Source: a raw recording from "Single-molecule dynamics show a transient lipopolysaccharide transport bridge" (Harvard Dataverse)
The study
The authors label one Lpt subunit at a time (LptA, B, C, D or E) in bacteria, inferred to be live Escherichia coli, and film single spots by TIRF, which lights only the side of each cell next to the coverslip. These proteins carry LPS from the inner to the outer membrane. Some recordings track movement (0.1 s per frame); others measure spot lifetimes (about 0.5-1.3 s per frame).

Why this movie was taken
It is one of several lifetime recordings of labelled LptA, the periplasmic subunit, in untreated cells; nobody chose it for what it shows. Grey is LptA; tag and dye are unknown. Cell outlines are not shown and no stimulus is recorded. Frames are 0.50 s apart, 0 to 74.8 s: the first 150 of 400 (200 s). The view is a spot-rich 30.7 µm square, 0.080 µm per pixel, smoothed, background-subtracted, with fixed contrast and no bleach or drift correction. Brightness and spot counts cannot be compared between movies. Spots can also vanish by bleaching, blinking or leaving the lit zone; some may be dye on the glass.

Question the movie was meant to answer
How long do individual LptA spots stay visible in one place in untreated cells?

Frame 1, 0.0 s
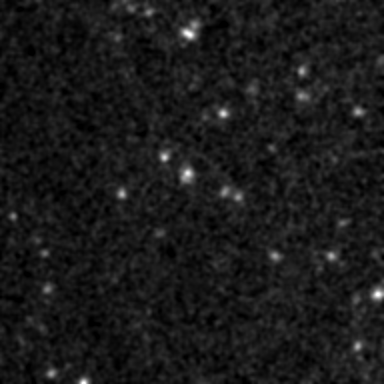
LptA is the periplasmic link in the machine that supplies lipopolysaccharide to the outer membrane of, presumably, live E. coli. From other work, the ABC transporter LptB2FG, with LptC, uses ATP to pull LPS out of the inner membrane and push it along a bridge of stacked β-jellyroll domains (LptC, LptA, then the periplasmic part of LptD), and LptD/E inserts it into the outer leaflet. LptA has no membrane anchor, so it should diffuse quickly when free and stay put only when docked at both ends, or at one. How long a spot persists in one place therefore probes how stable the bridge is, with bleaching setting an upper limit on what can be measured.

At the start, roughly two dozen LptA spots stand out, most compact and near the diffraction limit. A molecule roaming the periplasm would smear over much of a cell within a half-second frame, so these are probably held LptA, though dye on the glass would look the same. Some lie 1–2 µm apart, close enough to share a cell, but without outlines this is a guess. The brightest, slightly elongated spots may hold several LptA molecules or neighbouring bridges. Fainter, diffuse patches could be mobile or deeper LptA. One frame cannot show how long any of them stays bound.

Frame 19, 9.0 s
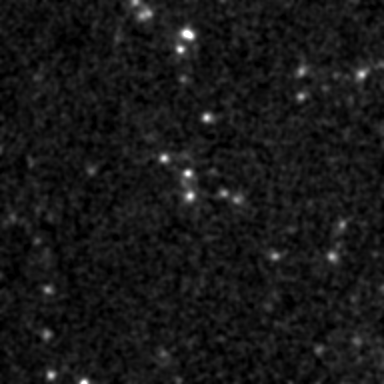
LptA now separates by behaviour into a lasting and a short-lived group, as expected if some molecules are docked while others only touch down. About a dozen spots, including the central ones, the close pair beside them and the pair at upper right, hold their places for all 9 s. Free periplasmic LptA could not do that, so these are probably seated in bridges, though dye on the glass would also stay put.

Other spots turn over. One bright central spot holds until 3 s and has almost gone by 4.5 s; several others also vanish, through unbinding, bleaching or blinking. Some bright spots show up at only one sampled moment, perhaps failed or one-ended docking. New arrivals include one near upper right that stays from 6 s and another below the central pair, faint at 6 s and bright by 9 s. A spot at 9 s lies about 1.3 µm from the lost central one; after that gap, it could be rebinding or a different molecule. Arrivals suggest that visible LptA is replenished from a mobile or dark pool.

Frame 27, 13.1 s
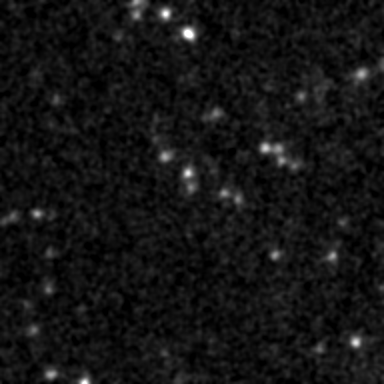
LptA keeps turning over beside a lasting set. The brightest upper spot, two of the central spots, the close pair beside them and several others still hold, so these have now stayed put for about 13 s, whether seated in bridges or stuck as dye on the glass.

There are two clear gains. About 2.4 µm from the brightest upper spot, a new LptA spot appears within one frame at 12.6 s and is nearly as bright by 13.1 s, as expected of abrupt docking rather than slow drift into the lit zone. To the right of the centre, two LptA spots appear by 11 s, a third by 12.6 s and a fourth by 13.1 s, strung over about 2.7 µm. That would fit one cell's length, so free LptA may be docking at separate sites in one cell, though a cell coming into the lit zone is possible.

Several longer-lived spots end: the lowest central one fades by 10.5 s, and the isolated spot above the centre and the brightest spot's close lower neighbour are gone by 12.6 s. The upper member of the upper-right pair elongates and shifts about 0.5 µm before vanishing, which could be loosened LptA or a second molecule. Faint LptA later appears about 0.7 µm from two of the lost sites; rebinding cannot be distinguished from new arrival.

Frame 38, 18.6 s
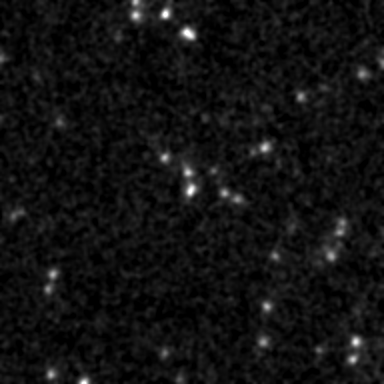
LptA in the four-spot string right of centre proves mostly short-lived: two of the four spots are lost by 14.1 s and a third has faded by 16.6 s, while the leftmost holds. Such piecemeal loss argues against a whole cell leaving the lit zone and fits separate dockings ending, or individual dyes bleaching or blinking.

LptA appears elsewhere meanwhile. The bright spot at lower right gains a partner about 1.4 µm away by 15.1 s, which stays. Nearby, another LptA spot is bright by 15.1 s, absent at 16.6 s, barely visible for the next 1.5 s, then back at the same place and the same brightness by 19 s. An unchanged position and brightness make blinking the simplest explanation, but rebinding at a surviving dock would look alike, so a disappearance need not be an unbinding. A spot above the centre lasts only about 3 s, perhaps a failed docking.

The brightest upper spot, two central spots and the close pair have now held for 18.6 s. The brightest remains elongated, as it has been since the first frame, so it probably contained more than one LptA from the start. The lower central spot brightens sharply at 18.6 s and may have gained a second LptA close by.

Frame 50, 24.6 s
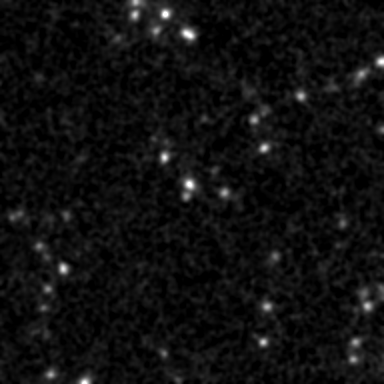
Some of the lasting LptA now reaches its end. The right member of the close pair, in place since the first frame, lasts to 20.6 s and is gone by 21.6 s, while its partner about 1.2 µm away stays, so one molecule unbound or its dye bleached. The upper central LptA is lost after 23.6 s. Just below it, a bright spot resolves by 22.6 s, perhaps a new docking beside older LptA.

The lower central brightening at 18.6 s had already fallen by 19.6 s, so any second LptA there was brief. A companion beside the spot above and to the right of centre likewise shows only at 20.6 and 21.6 s, consistent with a short touchdown, while that spot holds.

On the left, one LptA disappears by 20.6 s and another appears about 0.9 µm away by 21.6 s and stays; rebinding or a different molecule would look the same. The brightest upper spot and the remaining pair member have now held for 24.6 s.

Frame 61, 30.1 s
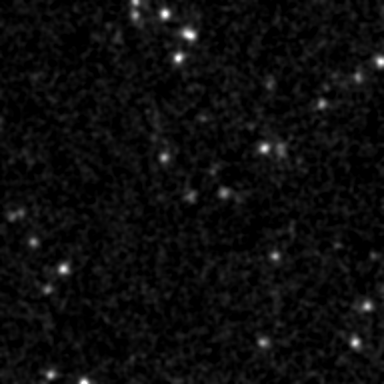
LptA near the centre now probably shows its mobile state as well as its docked one. The bright lower-central spot holds through 26.6 s, when it stretches upward, and its site is empty by 27.1 s, with fainter LptA about 1 µm below. Signal there is diffuse at 27.6 and 28.1 s, snaps into one bright compact spot at 28.6 s, and half a second later has spread into a streak roughly 2–3 µm long; a dim spot remains at 30.1 s. LptA released, caught for a single frame and released again along one cell's periplasm would look like this; a different molecule is also possible.

The lasting LptA right of centre has a companion about 1 µm away from 25.6 to 28.6 s, then another on its right by 30.1 s. Such repeated visits suggest brief dockings in the same cell. Below the brightest upper spot, new LptA is faint at 27.1 s and bright by 30.1 s. At lower right, the partner gained at 15.1 s ends by 25.6 s, after about 10 s; weaker LptA about 0.5 µm away lingers until 27 s, either loosened or a second molecule. The surviving member of the old upper-right pair is lost by 26.6 s, after a stay from the first frame. The brightest upper LptA has now held for 30 s.

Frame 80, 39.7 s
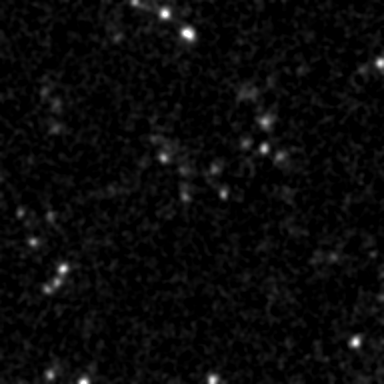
LptA is still held at a core of sites, while docking around them comes and goes. The brightest upper spot has now lasted 39.7 s, and the long-held spot above and right of centre has stayed too. That spot's right-hand companion is gone by 33.1 s. New LptA then appears about 2 µm above it by 38.2 s, and fainter spots flank it about 1.4 µm away at 39.7 s. This group spreads too widely in two directions for one cell about 1 µm across, so my earlier one-cell reading is less secure; neighbouring cells are likely.

Dwell times vary. LptA below the brightest spot dims at 31.6 s and is gone by 33.1 s, about 5 s after arriving. Another, at lower right, shows from 33.1 to 38.2 s. On the left, LptA settles between two lasting spots by 36.6 s and stays, perhaps a third bridge in one cell.

LptA at the far right is bright at 30.1, 35.1 and 39.7 s but faint or absent in between, consistent with blinking or repeated rebinding.

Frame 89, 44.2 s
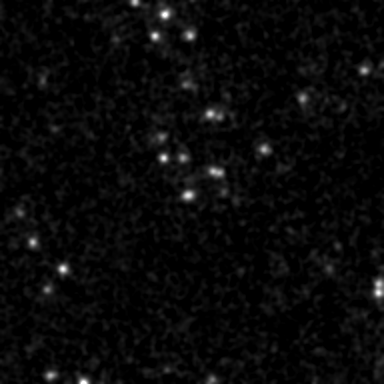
The brightest LptA spot now appears to give up part of its load. It stays bright and elongated through 42.2 s, then loses at least 45% of its signal within one frame at 42.7 s. What is left becomes rounder, with its centre moved by only about 0.1 µm. That fits one of two or more close LptA molecules unbinding or bleaching while another stays, and supports the earlier guess of neighbouring bridges.

LptA docking near the centre is again patchy. Above and right of centre, a diffuse patch 1–2 µm across at 39.7 s becomes compact at 40.2 s, holds for about a second and is diffuse again by 41.7 s, perhaps mobile LptA caught and let go. A companion left of the long-held spot brightens by 42.7 s and is lost by 44.2 s, while the long-held spot survives. Two LptA spots about 0.6 µm apart are resolved from 41.2 s onward, and the lower-central site brightens sharply at 42.7 s and holds.

Below and left of the diminished brightest spot, LptA newly docks by 43.7 s. On the left, the possible third bridge is gone by 42.2 s, after about 6 s, so it was a brief stay; its two neighbours remain. Bright LptA at lower right is halved at 43.2 s and gone by 43.7 s, about 31 s after it appeared. The remaining member of the first frame's close pair is fading by 44.2 s.

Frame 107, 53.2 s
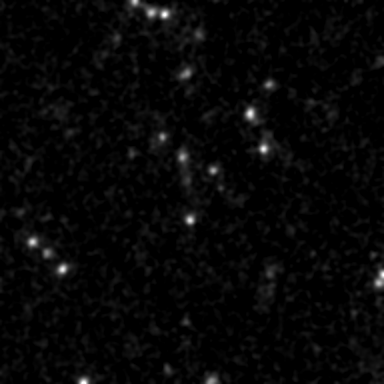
LptA is losing much of its oldest docked set, while mobile LptA may be re-engaging along the cells. Within five seconds, five spots present since the first frame end one by one: the last member of the close pair by 44.7 s, a left-hand spot by 45.2 s, one near the lower left edge by 46.2 s, the remainder of the brightest upper spot at 48.2 s, and the left of the two central spots 1.5 µm apart by 49.7 s. Separate endings with nearby LptA unaffected point to individual unbinding or bleaching, not a loss of focus. The brightest spot therefore disappeared in two steps 5.5 s apart, as expected of at least two LptA molecules. The spot that docked 2.4 µm from it at 12.6 s still holds; the newer one below and left of it is gone by 50.2 s.

The lower-central spot peaks again at 45.7 s and is gone by 47.2 s. LptA appears abruptly about 2 µm below at 47.7 s and stays, either the same molecule re-docking or another arriving. In line above this new spot, fainter LptA shows at 51.7 s and a tail extends from a held central spot at 53.2 s, as expected for LptA sliding along one periplasm. The line spans about 5 µm, so two cells end to end are also possible.

One of the closely resolved pair is lost by 50.2 s. Between the two surviving left-hand spots, LptA appears by 52.2 s, about 2.4 µm from where the earlier brief third spot sat, so this is a different site.

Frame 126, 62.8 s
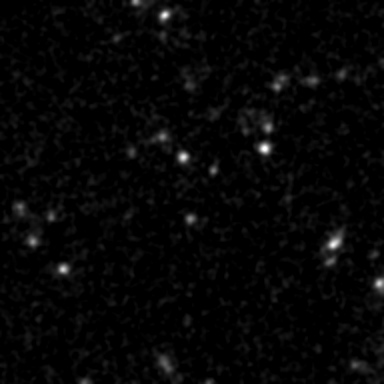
LptA repeatedly switches here between a spread-out, probably mobile state and a held one. The clearest case is above the centre. LptA there is compact at 58.7 s, compact again within about 0.3 µm of that place at 60.7 and 61.2 s, and then spreads into a haze about 2 µm long at 61.7 s. Repeated capture near one dock would look like this, although different molecules could be taking turns. The central spot with a tail at 53.2 s becomes compact and much brighter by 54.7 s, then dims by 56.2 s with faint LptA beside it, which fits a sliding molecule caught briefly next to held LptA, although blinking is possible.

At lower right, LptA that arrived at 51.7 s blurs at 53.2 s, is compact again by 53.7 s, stays through 59.7 s and is gone by 61.2 s, suggesting a loosely held molecule before it unbound or bleached. About 5.5 µm farther right, LptA arrives by 54.2 s, persists, and is bright and elongated at 62.8 s, so more than one molecule may now sit there.

The upper of the two bright spots above and right of centre shows as two about 1 µm apart at 54.7 s, as one by 56.2 s, and is gone by 58.2 s; the lower one holds. LptA between the left-hand pair is lost by 54.7 s, after about 2 s. The very bright spot at the lower edge loses more than half its signal in one step at 57.2 s and then holds, again as if several LptA molecules shared a site. The upper LptA that docked at 12.6 s has lasted 50 s.

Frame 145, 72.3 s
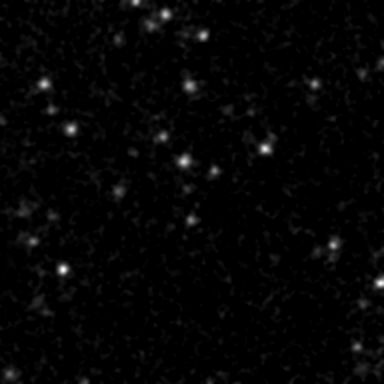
LptA docks afresh at upper left, where only faint LptA had been seen, while part of the older set holds. After faint, shifting signal at 65.3 and 65.8 s, one spot appears at full brightness at 66.3 s. A second, about 4 µm away, flickers at 66.3 s and is held from 67.3 s; both stay, with fainter LptA between them at 72.3 s. Two captures within about a second could share a cause, such as part of a cell settling closer to the glass, but faint LptA had been visible between these sites at 10–16 s and 34–43 s, so the cell was probably already lit and separate dockings along it remain likely.

Above the centre, LptA that was diffuse at 62.8 s is compact at 63.3 s and this time holds, as if finally caught.

A long-held central spot is nearly lost by 69.3 s; LptA then shows about 0.9 µm away at 70.8 s, is absent at 71.3 s and, from 71.8 s, is bright within about 0.3 µm of the old site. The displacement suits new docking better than simple blinking. At upper right, LptA seen from 65.8 s is lost by 72.3 s, but its neighbour about 2.2 µm away had appeared by 70.8 s, so they are separate molecules.

The elongated lower-right spot shrinks by 65.8 s but persists, supporting several LptA there. The upper spot that docked at 12.6 s has lasted about 60 s.

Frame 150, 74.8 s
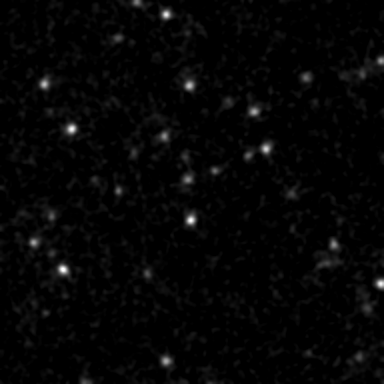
LptA near the centre appears to leave one site and spread before being held again. The bright spot newly docked beside the old central site survives through 72.8 s, but by 73.3 s only faint LptA remains. Diffuse LptA then lies just below and becomes compact by 74.8 s, about 1.4 µm from the lost site, while the lower spot in the same line brightens from 73.8 s. Release, sliding and recapture in one periplasm would fit, though separate molecules and blinking are possible.

Elsewhere, LptA docks low in the field, where earlier visits had been brief, faintly at 73.3 s and stably from 73.8 s. Another spot above the long-held one right of centre strengthens from 74.3 to 74.8 s. The upper-right LptA is gone by 73.8 s, with LptA about 0.9 µm away at 74.8 s.

The longest well-followed stays are of LptA that docked after the start: right of centre for about 64 s, the upper spot for 62 s, and two left-hand spots for about 54 and 50 s, all still held. Of the bright spots present at 0 s, only the one at the lower edge remains, dimmed. Visible stays thus range from about a second to beyond this excerpt. The diffuse signal over the whole field has meanwhile faded about fivefold, probably largely through bleaching, so these times cannot be read directly as bridge lifetimes.

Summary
LptA is the soluble periplasmic link of the LPS bridge. It should roam when free and stay put when docked, so each compact, stationary spot is probably held LptA, while hazy patches are probably mobile LptA. About two dozen spots were present at 0 s, and turnover began within seconds. Some visits lasted about a second; others lasted about 6 s (third left-hand spot, gone by 42.2 s), 10 s (from 15.1 s, lower right) or 31 s (bright lower-right spot, 12 to 43 s). The brightest first-frame spot was lost in two steps, at 42.7 and 48.2 s, amid the separate endings of four other first-frame spots between 44.7 and 49.7 s. Release, spreading and recapture may have occurred at 26.6–30.1 s and 72.8–74.8 s. New LptA settled throughout, including two upper-left spots at 66.3–67.3 s, so visible LptA was being replenished.

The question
The movie answers partly. Individual LptA spots stay from about 1 s to more than a minute. Of 20 bright spots in the first frame that lasted at least 2 s, 14 were still followed at 10 s, 11 at 20 s, 8 at 30 s, 4 at 45 s and 1 at 60 s, so about half had ended between 20 and 30 s. Several spots that docked later were still held at 74.8 s: right of centre (from 11.0 s, 64 s), the upper spot (from 12.6 s, 62 s), two on the left (about 54 and 50 s) and one lower-central (from 47.7 s, 27 s). Each counts as one molecule only if no exchange was missed.

These are lower bounds on residence. Diffuse signal across the field fades about fivefold with a time constant near 33 s, and another LptA recording fades similarly (about 26 s). Bleaching at this rate could by itself account for much of the loss of first-frame spots. Stays over 40 s occur in that recording and in one of LptB too, so long stays do not by themselves identify a complete bridge. Blinking and glass-bound dye add further doubt; longer dark gaps between exposures would separate bleaching from unbinding.

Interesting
1. LptA haze 1–2 µm across becomes compact, and can spread again: above and right of centre it is compact only from 40.2 to 41.2 s; above the centre it is compact at 58.7 and 60.7–61.2 s, hazy at 61.7 s, then held from 63.3 s. This could be mobile LptA captured by a dock. Moderately sure of the change, less of the cause. Test: 0.1 s tracking with cell outlines, comparing LptA mutants that cannot bind LptC or LptD.

2. LptA reappears at lost sites: lower right (lost at 16.6 s, back at the same place and brightness by 19 s), far right (bright runs near 30, 35 and 39 s), and above the centre at 58.7–63.3 s. This could mean a persistent LptD/E or LptC dock that accepts successive LptA molecules; in other work LptA is recruited only where its inner- and outer-membrane partners are correctly assembled (PMC8727689). Low confidence, since blinking explains the fast cases, especially the lower-right one. Test: two-colour imaging with LptD, and dye blinking measured in fixed cells.

3. The elongated brightest spot lost at least 45% of its signal in one frame at 42.7 s, became rounder with a shift of about 0.1 µm, and lost the rest at 48.2 s. The bright lower-edge spot also dropped by more than half in one step at 57.2 s. Several bridges may cluster. Good confidence in multiple molecules, low in clustered bridges, since a dye cluster on the glass would bleach the same way. Test: step counting and super-resolution imaging with labelled LptD.

